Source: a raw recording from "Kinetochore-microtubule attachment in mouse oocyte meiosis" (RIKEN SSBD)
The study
The authors ask how the stability of attachments between kinetochores and spindle microtubules is regulated over time during meiosis I in mouse oocytes, looking at Aurora B/C kinase, Cdk1 and the phosphatase PP2A.

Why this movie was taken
It is one recording of a set in which different PP2A regulatory subunits (B56, B55, PR72), each fused to three mEGFPs, are filmed in oocytes, apparently to compare where they are. It was not chosen for what it shows. Here the subunit is B56, according to the folder and file names; the isoform is not given. No drug or other treatment is stated. Left panel: confocal fluorescence, maximum projection of 17 planes 1.5 µm apart, so depth is lost; green is the B56 fusion, magenta is H2B-mCherry (chromosomes). Right panel: transmitted light, middle plane only. Field 30 µm; 66 frames about 15 min apart, 0 to 976 min; 21 are missing and black. The stage at the start is not recorded. Whole-field jumps are probably the microscope re-centring. Contrast is fixed per channel for this movie, so a weak channel may show mostly background; bleaching is uncorrected.

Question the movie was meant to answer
Where is the B56 fusion relative to the chromosomes, and does its distribution or brightness change over time?

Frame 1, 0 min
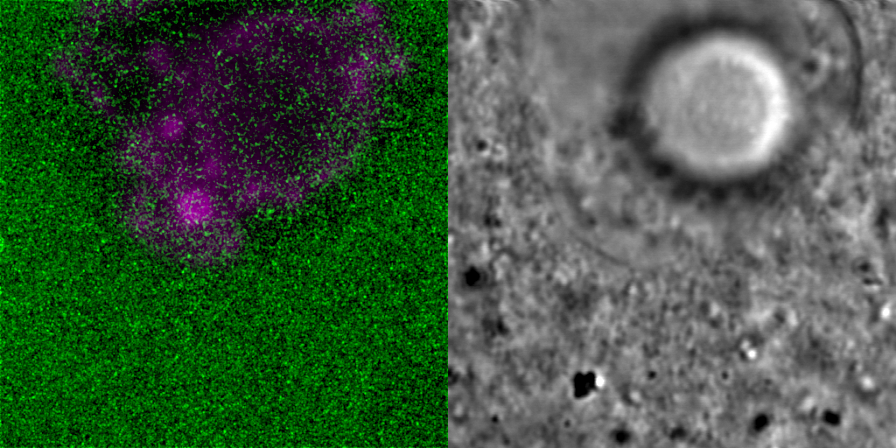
This mouse oocyte is still in prophase I, with its nucleus (the germinal vesicle) intact. In transmitted light, part of the nuclear envelope shows as thin arcs around smooth nucleoplasm and one large, refractile nucleolus, set against granular cytoplasm. H2B-mCherry marks chromatin that is not yet condensed into separate chromosomes: a diffuse haze lies around the nucleolus, with brighter clumps beside it that are probably chromocentres, where pericentromeric heterochromatin gathers.

The B56 fusion fills the cytoplasm and is much weaker over the nucleus, so most of it seems to be kept out by the envelope. The grainy signal still seen there could be noise or cytoplasm above and below the nucleus in the projection, and it forms no distinct foci on chromatin.

On meiotic resumption, rising Cdk1 activity normally triggers envelope breakdown. Chromosomes then condense into bivalents, a spindle assembles, and kinetochores gradually gain stable microtubule attachments over several hours before anaphase I. Aurora B/C phosphorylates kinetochore proteins and destabilises attachments; PP2A can oppose this, and in other work B56 brings it to kinetochores through BubR1. Breakdown would give cytoplasmic B56 access to the chromosomes, so the movie can test whether it concentrates there, and when.

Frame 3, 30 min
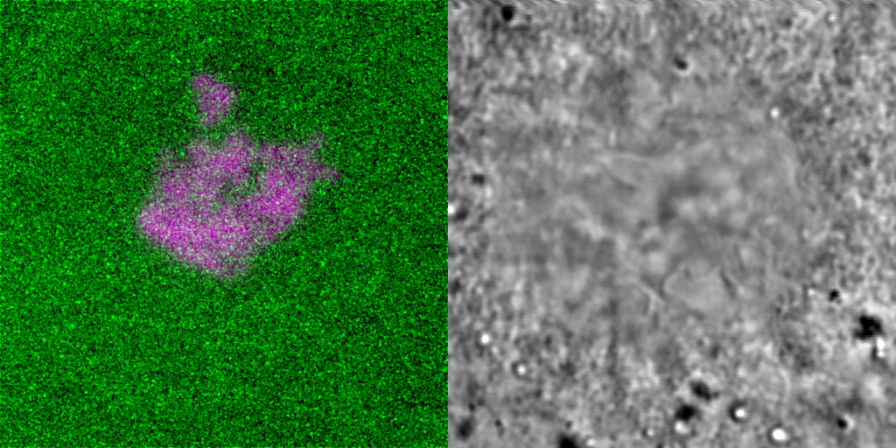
The oocyte has resumed meiosis and its germinal vesicle has broken down. By 15 min the B56 fusion had largely filled the former nuclear area, staying weaker mainly over the nucleolus, so the envelope had already lost its barrier while the nucleolus persisted, smaller and less sharp. By 30 min the nucleolus is gone, as expected when Cdk1 activity rises, lamins are phosphorylated and ribosomal RNA synthesis stops.

Chromatin has drawn together from a shell around the nucleolus into a compact, brighter H2B mass, with one clump still apart; condensation probably concentrates the histone, though individual bivalents cannot be resolved. The area around it remains smoother than the granular cytoplasm, so large organelles have not yet moved in, and its thin curved lines may be folded envelope remnants.

B56 can now reach the chromosomes, but it forms no clear foci there. Its overlap with H2B could simply be cytoplasmic protein in the projection, so kinetochore recruitment is not yet shown.

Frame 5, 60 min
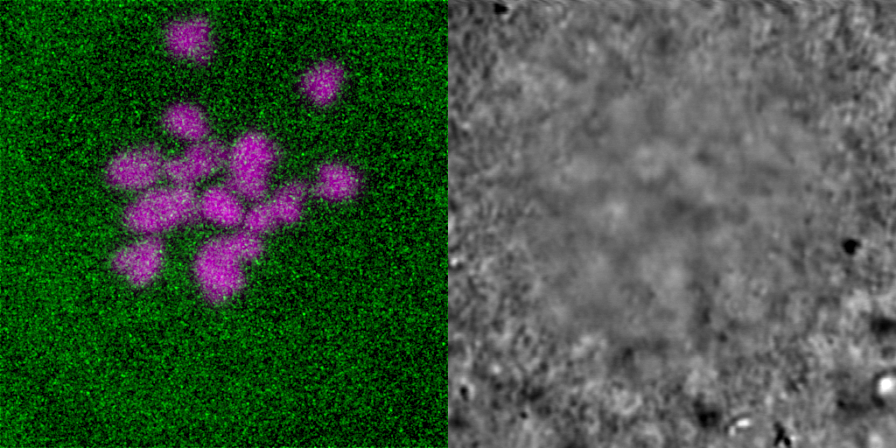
The oocyte has resolved its condensed chromatin into separate chromosomes. The mass broke into joined lobes by 45 min and is now about a dozen compact, rounded H2B bodies. A mouse oocyte has 20 bivalents, so the larger bodies probably contain several that touch or overlap in projection. Condensin, under Cdk1 control, probably drives the compaction. The chromosomes also spread apart, several standing well away from the group; early microtubules may push them outward, but the spindle is unlabelled. They are not yet aligned.

The envelope-like lines have gone, consistent with membrane dispersal, while the chromosome region remains organelle-poor.

The B56 fusion dims throughout the cytoplasm, with no matching build-up on chromosomes. Bleaching, a shift in imaging depth or real protein loss could explain this, so it is not evidence of relocation. Its fine speckle over H2B resembles the surrounding noise, leaving kinetochore recruitment unproven; a weak kinetochore pool could still be hidden.

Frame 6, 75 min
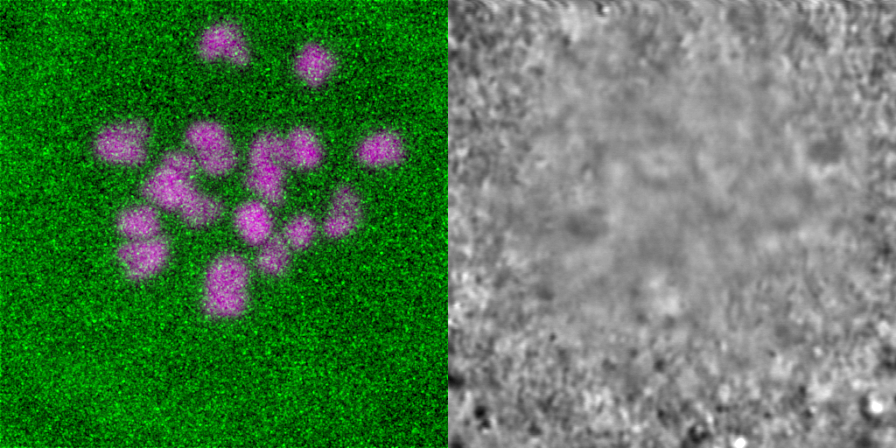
The oocyte is still dispersing its chromosomes in early prometaphase I. Joined H2B masses have come apart, leaving roughly fifteen bodies, some lobed or touching, with wider gaps between them. This is closer to the expected 20 bivalents, although overlap in projection still hides some. They form neither a plate nor a clear ring. In other mouse oocyte work, a growing ball of microtubules pushes chromosome arms outward before a bipolar spindle forms, while kinetochore attachments are few and unstable. The same process would explain this spreading, but the unlabelled spindle leaves that a guess. The chromosomes still lie within the organelle-poor zone, which has kept its smooth texture.

The B56 fusion is brighter again throughout the cytoplasm and between the chromosomes. Bleaching or lasting protein loss alone therefore cannot explain the dimming at 60 min; a temporary shift in imaging depth is more likely. Its grain over H2B still matches the surroundings, with no paired foci to mark kinetochores.

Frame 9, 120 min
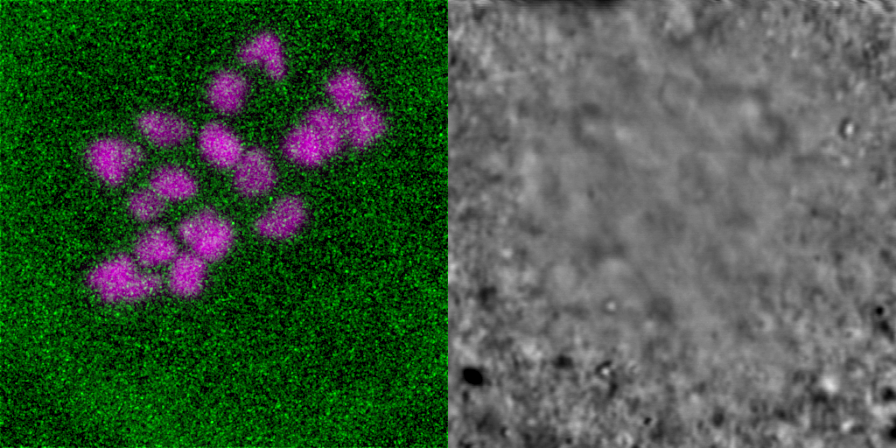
The oocyte is still in prometaphase I, and its chromosomes are reorganising rather than simply dispersing. At 90 min they were widely spread, with some touching. By 120 min about fifteen H2B bodies, some probably containing several bivalents, occupy a loose oblique band, with clusters toward both ends and single bodies between. This is not a metaphase plate. In other mouse oocyte work, chromosomes are carried around the surface of the microtubule ball and gather into a belt as the spindle elongates. That could be starting here, but a tilt of the whole chromosome set could look similar in projection, and the spindle axis cannot be read. The chromosome region stays smooth and organelle-poor.

The B56 fusion is dimmer again, especially around the chromosomes, whereas H2B is not. That weakens my earlier depth explanation; selective bleaching or real loss remains possible. The grain over chromosomes forms no paired foci, so kinetochore enrichment is still not shown.

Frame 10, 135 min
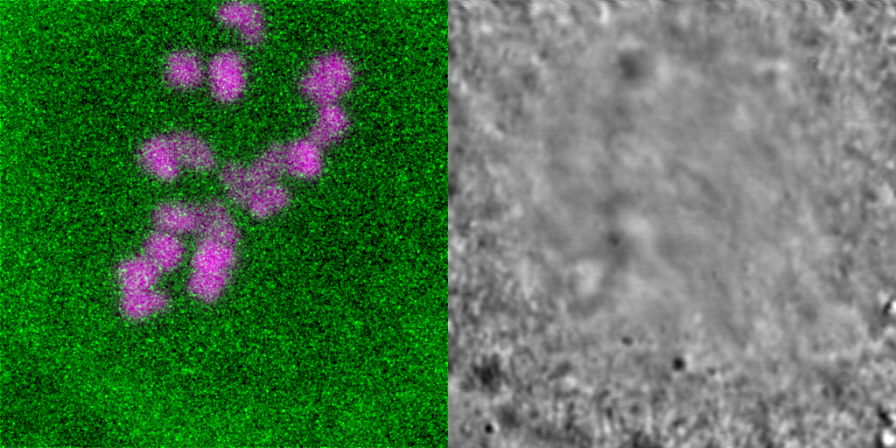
The oocyte is still in prometaphase I, and its chromosomes keep changing neighbours. The H2B bodies that stood apart at 120 min now form touching, chain-like groups: one arm curves from the centre to one end of the set, a tighter cluster lies at the other end, and a few bodies remain separate. This is neither a plate nor a clear belt, so the band at 120 min may have been a passing view rather than the start of alignment. Motors and growing microtubules probably move the chromosomes along the spindle surface, but rotation of the whole set could also bring them into line in projection. Some central bodies have weaker H2B signal, probably because they lie deeper or partly outside the imaged planes.

The B56 fusion has brightened again around the chromosomes, so neither bleaching nor lasting loss alone explains the dip at 120 min. Its grain still forms no reproducible paired foci on H2B. The chromosome region remains organelle-poor.

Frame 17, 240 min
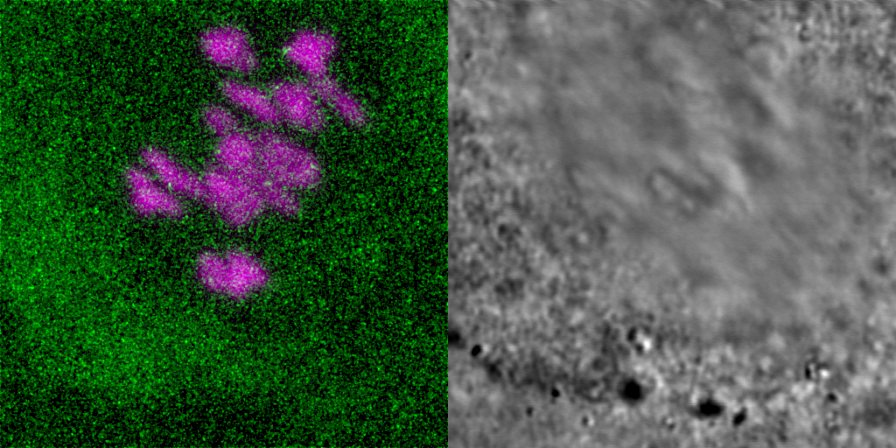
The oocyte has built a bipolar spindle and its bivalents are biorienting, although they do not yet form a tight plate. Up to 165 min most chromosomes were rounded and scattered. By 210 min many were elongated and nearly parallel, ranked in an oblique band across their shared long axis. Such stretching is expected when homologous kinetochores are pulled toward opposite poles while chiasmata hold them together. Fine streaks in the organelle-poor zone run roughly along the same axis, probably spindle fibres. The band tightened by 225 min but is looser at 240 min, with bivalents at both ends standing apart. Unstable attachments being corrected, or a tilt of the spindle, could explain this.

The B56 fusion is now weaker around the chromosomes than in nearby cytoplasm, perhaps partly excluded from the spindle. A few pinpoint spots on H2B stand out above the grain at 240 min. These are the first candidates for kinetochore enrichment, but they are too sparse and unpaired to establish it.

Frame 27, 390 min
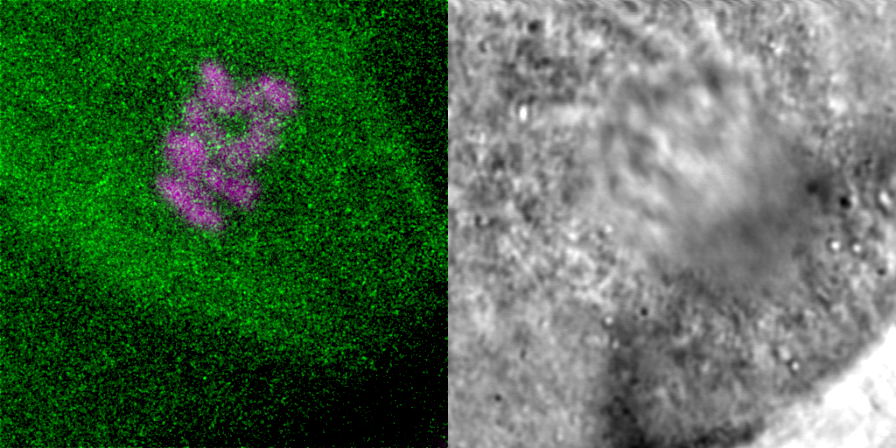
The oocyte has probably passed through anaphase I between 360 and 390 min, with the frame between them missing. Up to 360 min its bivalents lay in parallel ranks, many elongated along a shared axis, which strengthens the case for biorientation, though gaps between them left no tight plate. By 390 min, H2B forms one smaller, dimmer group with a central gap, and both its area and its total signal are about half of before. APC/C-driven separase activity normally releases homologues at this step. Sister oocytes in this set divide at about the same age; one shows two separated sets near 405 min, then a single set with little more than half the signal. Here the partner set is not in view, so the separation itself went unrecorded, and loss of chromosomes from the imaged planes remains possible. The nearby cortex fits spindle migration, though re-centring could also bring it in.

The B56 fusion fades around the spindle by 360 min, then rebounds cell-wide. From 285 to 360 min five or six small spots per frame lie on H2B, where the grain predicts two or so; before 240 min there was no such excess. In other work PP2A-B56 accumulates at kinetochores during metaphase I [PMC7072534]. These spots may be that pool, but they are sparse and unpaired, and few remain at 390 min.

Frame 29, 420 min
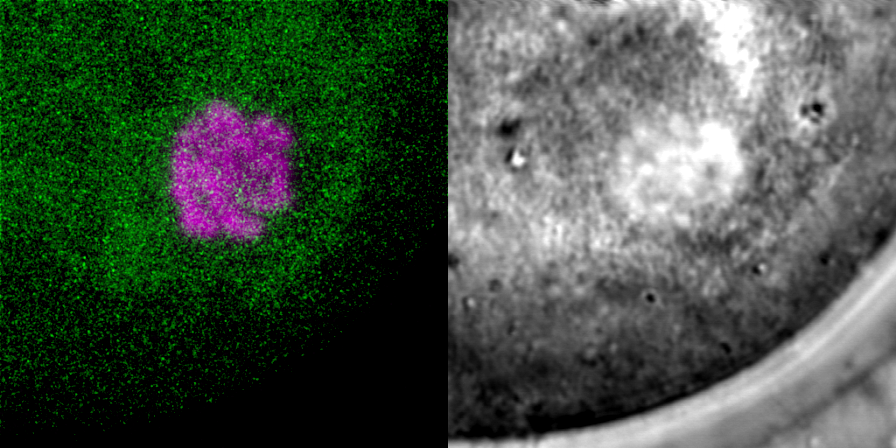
The oocyte has packed one chromosome set into a compact, lobed mass about 9 µm across, probably the set it keeps after anaphase I. H2B is bright again, so depth no longer hides part of it, yet its total signal is only about 60% of that before 390 min. That is hard to reconcile with all the bivalents at one equator and fits a single group of separated homologues; a sister oocyte shows a mass of the same size after its two sets moved apart. Segregated chromosomes normally draw together at the spindle pole in late anaphase and telophase. The clearer zone in transmitted light is now little wider than the chromosomes and has no streaks. No partner set or polar body is in view, so cytokinesis is not shown.

More of the oocyte edge and surrounding zona is in view, but the chromosomes remain well inside the visible cortex. Re-centring prevents using this to establish spindle migration.

The B56 fusion is dimmer in the cytoplasm and lower over the chromatin mass than just around it, as if the packed chromosomes leave little room for it. No kinetochore foci stand out.

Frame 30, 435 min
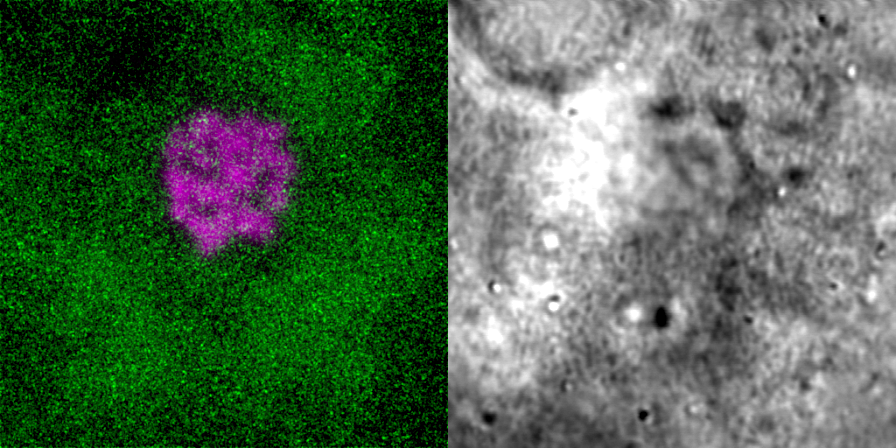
The oocyte keeps its single chromosome set in one compact, lobed group, about 9–10 µm across and still with about 60% of the H2B signal seen before 390 min. This is still best read as one set after anaphase I. Small H2B-poor gaps have opened inside, probably because the chromosomes are beginning to loosen or the group is tilted.

The group's surroundings have changed more. The visible cortex has left the field, and a smooth, sharply rounded body now curves toward the chromosomes, with a pale zone between. B56 is weak there and it holds no H2B. Similar spheres lie in the cytoplasm of sister oocytes before any division, so this is more likely an inclusion, perhaps a droplet left by injection, than the first polar body. Oocyte rotation or re-centring probably brought it into view. The partner chromosome set remains out of view.

The B56 fusion is uneven around the chromosomes. It remains clearly lower over the chromatin mass than beside it, so packed chromatin still excludes rather than recruits it, and no paired foci appear.

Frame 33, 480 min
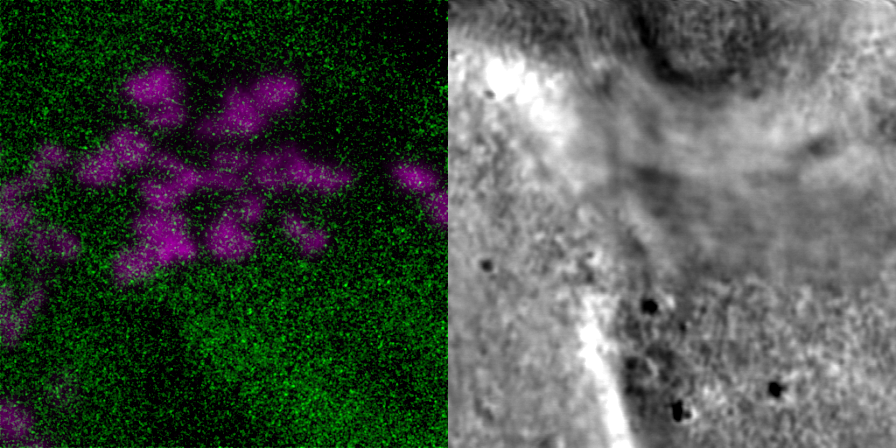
The oocyte has divided into two compartments, and its chromosomes have spread out as it leaves meiosis I. The compact set has broken into many lobed H2B bodies across almost the whole field. Blank frames hide how this began. Sister oocytes show the same scattering one to two hours after anaphase I and before a new plate forms, so it is probably the normal disassembly of one spindle and start of the next, not missegregation.

A cleft now partly separates two granular cytoplasms. B56 fills both but is weak along the cleft, as expected of a gap between cells or a furrow. H2B lies on both sides: most bodies are in and around a smooth, faintly streaked zone that is probably a spindle forming in the oocyte, while those across the cleft are probably the polar body's set, now back in view. Actomyosin normally cuts off the polar body here. Chromosomes cannot be counted, so a segregation error is not excluded.

The smooth rounded inclusion lies beside the cleft and holds no H2B.

B56 is low around many chromosomes and still forms no paired kinetochore foci.

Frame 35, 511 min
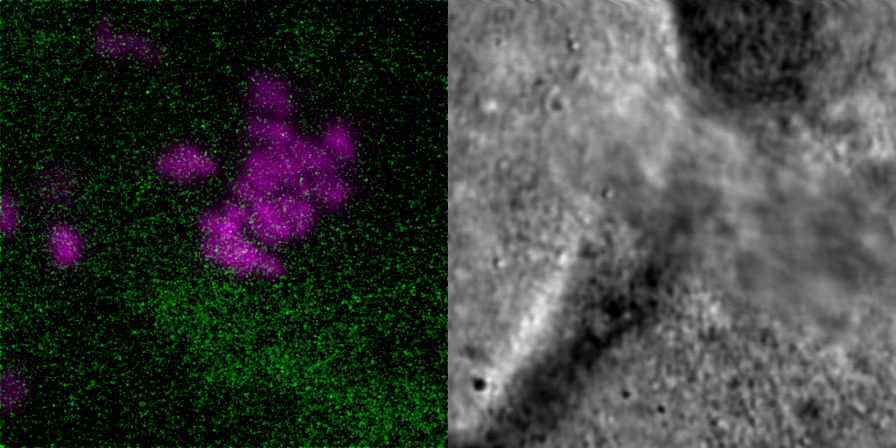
The dividing oocyte has regathered most of its visible chromosomes. The H2B bodies spread across the field at 480 min are now mainly one lobed group about 13 by 8 µm, with a few smaller bodies separate in the compartment across the cleft. Spindle forces probably drew the main group together toward metaphase II, although rotation may contribute.

The cleft persists at a new angle, as expected if the dividing pair turned or the field re-centred. The main group overlies the smooth zone at its inner end, between the two granular cytoplasms. Projection may place it falsely near the cleft. The separate bodies across it are best read as polar-body chromosomes, only partly in view; sister oocytes show such scattered bodies in the polar body beside a gathering oocyte set. The uneven numbers in view therefore do not show abnormal segregation, though they cannot exclude it.

B56 is now clearly stronger in the cytoplasm below the main group than across the cleft, perhaps from a difference in depth or protein content. It still forms no paired foci on chromosomes.

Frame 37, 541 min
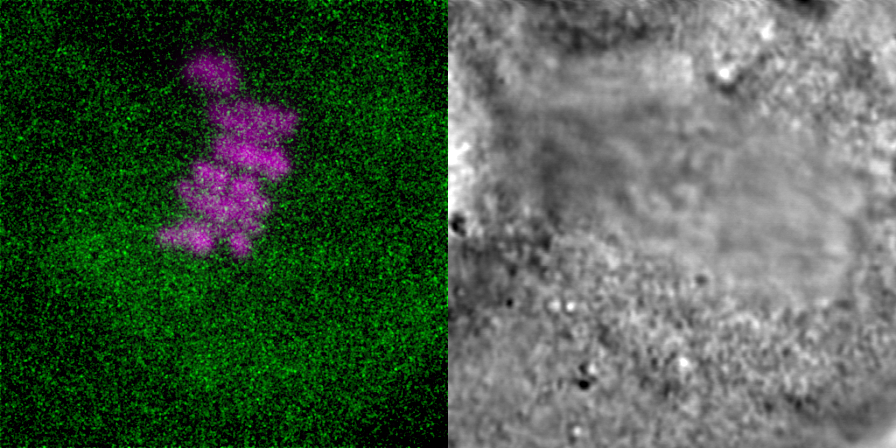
The oocyte has aligned its chromosomes across a new bipolar spindle, most likely that of meiosis II. The lobed mass at 511 min is now an oblique band about 12 by 7 µm. It lies across a smooth, faintly streaked, barrel-shaped zone that extends to both sides, as expected of a spindle excluding organelles. One H2B body sits beyond the band's end, so alignment is incomplete. The total H2B signal is about half that of the bivalents before 390 min, as expected if homologues separated and one set stayed. A stalled, undivided meiosis I would not explain that loss with the plate fully in view. Balanced pulling from opposite poles probably drew the chromosomes in; they still cannot be counted.

The chromosomes across the cleft are no longer in view, and at most its edge remains. Rotation or re-centring could hide them.

The B56 fusion is more even and brighter through the visible cytoplasm. It is now slightly stronger over H2B than just beside it, the reverse of the compact stage, but it forms no paired foci, so kinetochore enrichment remains unproven.

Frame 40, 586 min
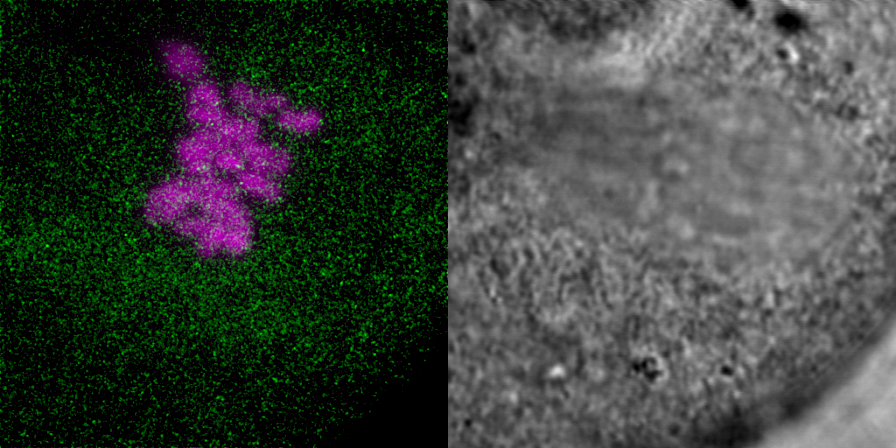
The oocyte is keeping its bipolar spindle without visibly entering another anaphase, while its chromosomes shift within a loose plate. At 571 min, gaps split the band into subgroups and a small H2B body projected along the spindle. By 586 min the main gap has largely closed, but this side arm remains and one body still lies beyond the plate's end. Uneven microtubule pulling or incomplete congression could explain this, although tilt may also contribute. The persistent, faintly streaked spindle, with total H2B still well below that of meiosis I, fits prometaphase II going on toward arrest.

The outlying body lies near a pale rim around a rounded area where B56 is poor. This is probably the smooth inclusion seen earlier, slightly out of focus, rather than the cleft.

The B56 fusion is weaker through the cytoplasm while H2B is not. Sister oocytes filmed the same day show similar swings, so an imaging cause is more likely than bleaching or protein loss. B56 is slightly stronger over H2B than beside it, but the grain there forms no consistent paired foci.

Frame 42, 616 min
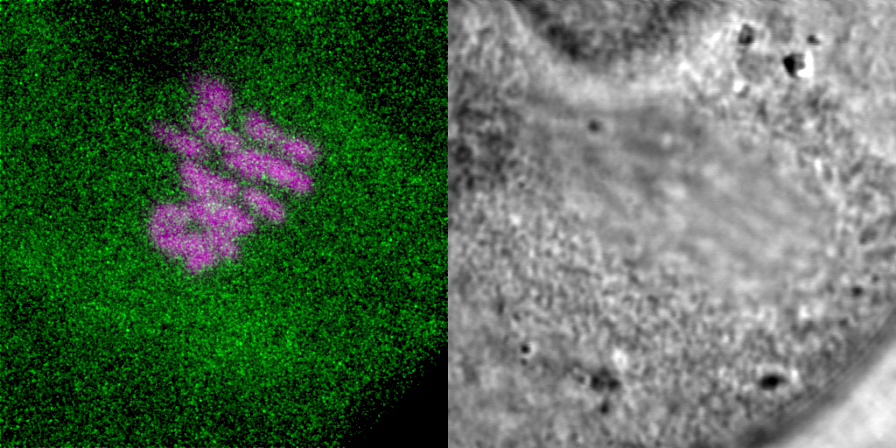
The oocyte is holding its chromosomes under clear tension along the spindle but not congressing them into a tight plate. At 586 min they were mostly rounded lobes. By 601 min many were elongated and parallel, and at 616 min the rods run obliquely with the spindle streaks, so spindle and chromosomes turned together or the oocyte did. The outlying body has rejoined the group, while a ring-like cluster persists at the opposite end.

Stretched rods resemble the bivalents at 210–345 min, but total H2B remains lower than it was then, so they are more likely meiosis II chromosomes, dyads whose sister kinetochores are pulled toward opposite poles. Overlap in end-to-end segments could make them look longer. Two separating sets are not visible. The rounded body across the pale gap is clearer; without H2B, and with little B56, it is better read as an inclusion than as a polar body.

The B56 fusion brightens throughout the cytoplasm, so the dimming at 586 min was not just bleaching or lasting loss. Its signal over H2B rises too and stays a little above the surroundings, without consistent paired foci.

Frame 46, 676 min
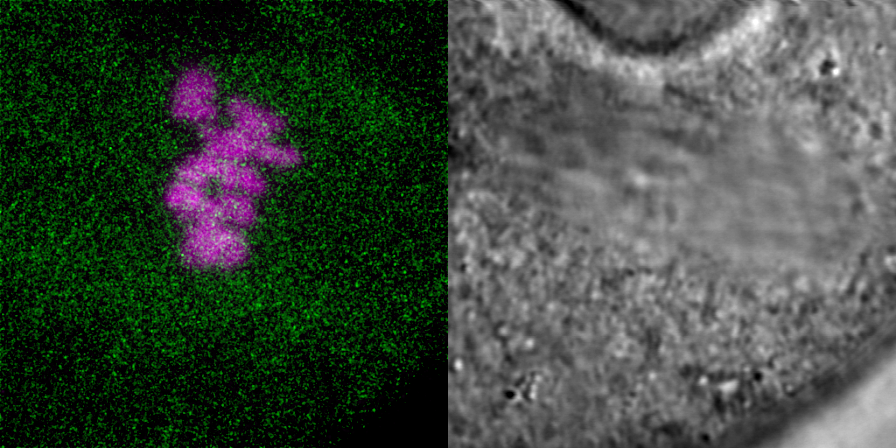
The oocyte maintains its bipolar spindle without visible anaphase, and its chromosomes have drawn into a narrower but still irregular plate. The stretched rods of 616 min are mostly shorter, overlapping lobes by 661 min; at 676 min they form a chain about 13 µm long, with a small central gap. The spindle streaks now run across this chain, having turned from their oblique course. They still lie largely in the imaging plane, so tilt alone poorly explains the shortening; reduced tension or closer packing is likelier. One rod still points along the spindle.

The body that rejoined the group at 616 min, or another, stands apart at 661 min and lies closer at 676 min, so congression remains unstable, as in prometaphase II. The rounded inclusion shows no H2B.

The B56 fusion dims throughout the cytoplasm while H2B does not, and the signal over the chromosomes now stands clearly above its surroundings. At 360 min equally bright H2B lay in even dimmer cytoplasm with no such excess, so simple bleed-through explains it poorly. The oocyte is probably retaining a weak chromosomal pool of B56, although no paired kinetochore foci appear.

